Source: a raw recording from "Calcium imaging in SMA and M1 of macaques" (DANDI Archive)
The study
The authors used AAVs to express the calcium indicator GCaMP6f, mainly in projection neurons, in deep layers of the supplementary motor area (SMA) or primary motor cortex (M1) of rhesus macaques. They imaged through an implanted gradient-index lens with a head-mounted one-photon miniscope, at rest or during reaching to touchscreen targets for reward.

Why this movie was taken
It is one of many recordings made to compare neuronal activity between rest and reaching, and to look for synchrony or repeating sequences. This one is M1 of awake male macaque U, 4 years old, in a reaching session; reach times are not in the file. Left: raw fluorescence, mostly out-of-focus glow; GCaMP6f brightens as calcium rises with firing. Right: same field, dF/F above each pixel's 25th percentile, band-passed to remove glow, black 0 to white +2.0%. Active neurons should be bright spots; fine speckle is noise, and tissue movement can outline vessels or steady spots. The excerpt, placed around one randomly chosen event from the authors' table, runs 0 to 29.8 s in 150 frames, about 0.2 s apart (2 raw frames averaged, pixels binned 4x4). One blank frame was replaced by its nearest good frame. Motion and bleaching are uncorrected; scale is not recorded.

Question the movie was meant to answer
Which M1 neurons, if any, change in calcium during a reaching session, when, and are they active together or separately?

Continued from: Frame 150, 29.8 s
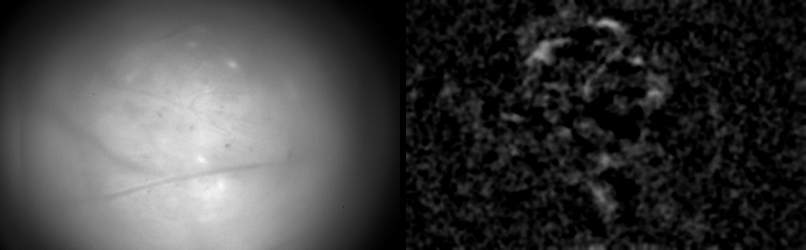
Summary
Deep-layer M1 projection neurons report firing through GCaMP6f: calcium enters during spikes, brightens the indicator, then is pumped out. The soma below the long vessel behaves most like a firing neuron. It brightened at 0.8–1.6 s, stayed raised from 2.6 to 5.8 s, rose again at 7.0–7.8 s, and gave brief rises peaking at 13.4, 17.4 and 21.2–22.0 s, with fades between. It was largely quiet from 8.6 to 13 s and after 23 s. The upper soma was raised for most of the first 6 s, dipping at 2.0–2.4 s, then rose weakly at 8.2–8.6, 23.0–23.4 and 27.8–29.0 s. The soma just above the vessel rose from 29.2 s.

Much of the remaining signal is probably vascular. Red cells absorb the background glow, so plasma gaps pass as bright streaks, always in one direction, along the upper arc (most of 0–26 s, and again from 29.2 s) and outward along the hairpin loop's upper limb (for example 5.2–5.8, 22.8–23.8 and 27.0–28.0 s). Larger vessels changed together at 11.6, 18.8–20.4 and 25.6 s, favouring blood-volume change or a focus shift; sideways movement of the whole field stayed within a few percent of a soma's width.

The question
The movie answers this partly. One neuron, below the long vessel, probably changes its calcium repeatedly; the best evidence is its compact rise and decay at 17.2–18.8 s and 21.2–22.8 s. Another reaching recording of what appears to be the same field has strong, long-lasting rises near this soma and the one just above the vessel, supporting both as neurons. The upper soma is tentative. Its activity followed the lower soma's in the first 10 s (correlation 0.66, higher than nearly all other tissue), which could be shared firing or a shared focus or blood change. Afterwards the two were unrelated, so tight synchrony is not shown. Patches that brightened with the lower soma at 22.0 s lacked matching somata, and one vanished by 22.2 s. In mouse cortex, blood absorption alone can change fluorescence as much as activity sensors do (PMC12119086). Silent or weakly labelled neurons would be missed, and without reach times no burst can be linked to reaching.

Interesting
1. Streaks travel in file along the upper arc, about 0.8 s apart at 24.0–25.6 s. They probably show single-file red-cell flow, so this preparation may report capillary perfusion alongside firing. I am fairly confident; labelling plasma with a fluorescent dextran and line-scanning the capillary would test it.

2. Flow varies: arc streaks move about twice as fast at 24–29 s as near 2 s, and a faint one slows to less than half the early speed at 20.0–20.8 s as the larger vessels change. Dark bands fill several capillaries at 27.0–29.2 s. This could be vasomotion, local flow control or focus shift. Confidence is moderate for the speeds and low for the cause; imaging with a calcium-independent fluorophore, plus pulse and respiration records, would help.

3. A central patch appears at 10.0 s and fades over about a second without a distinct soma. It could be neuropil or a deeper neuron, or absorption in nearby capillaries. Confidence is low; two-photon imaging, or simultaneous excitation at GCaMP's isosbestic wavelength, would test for calcium.

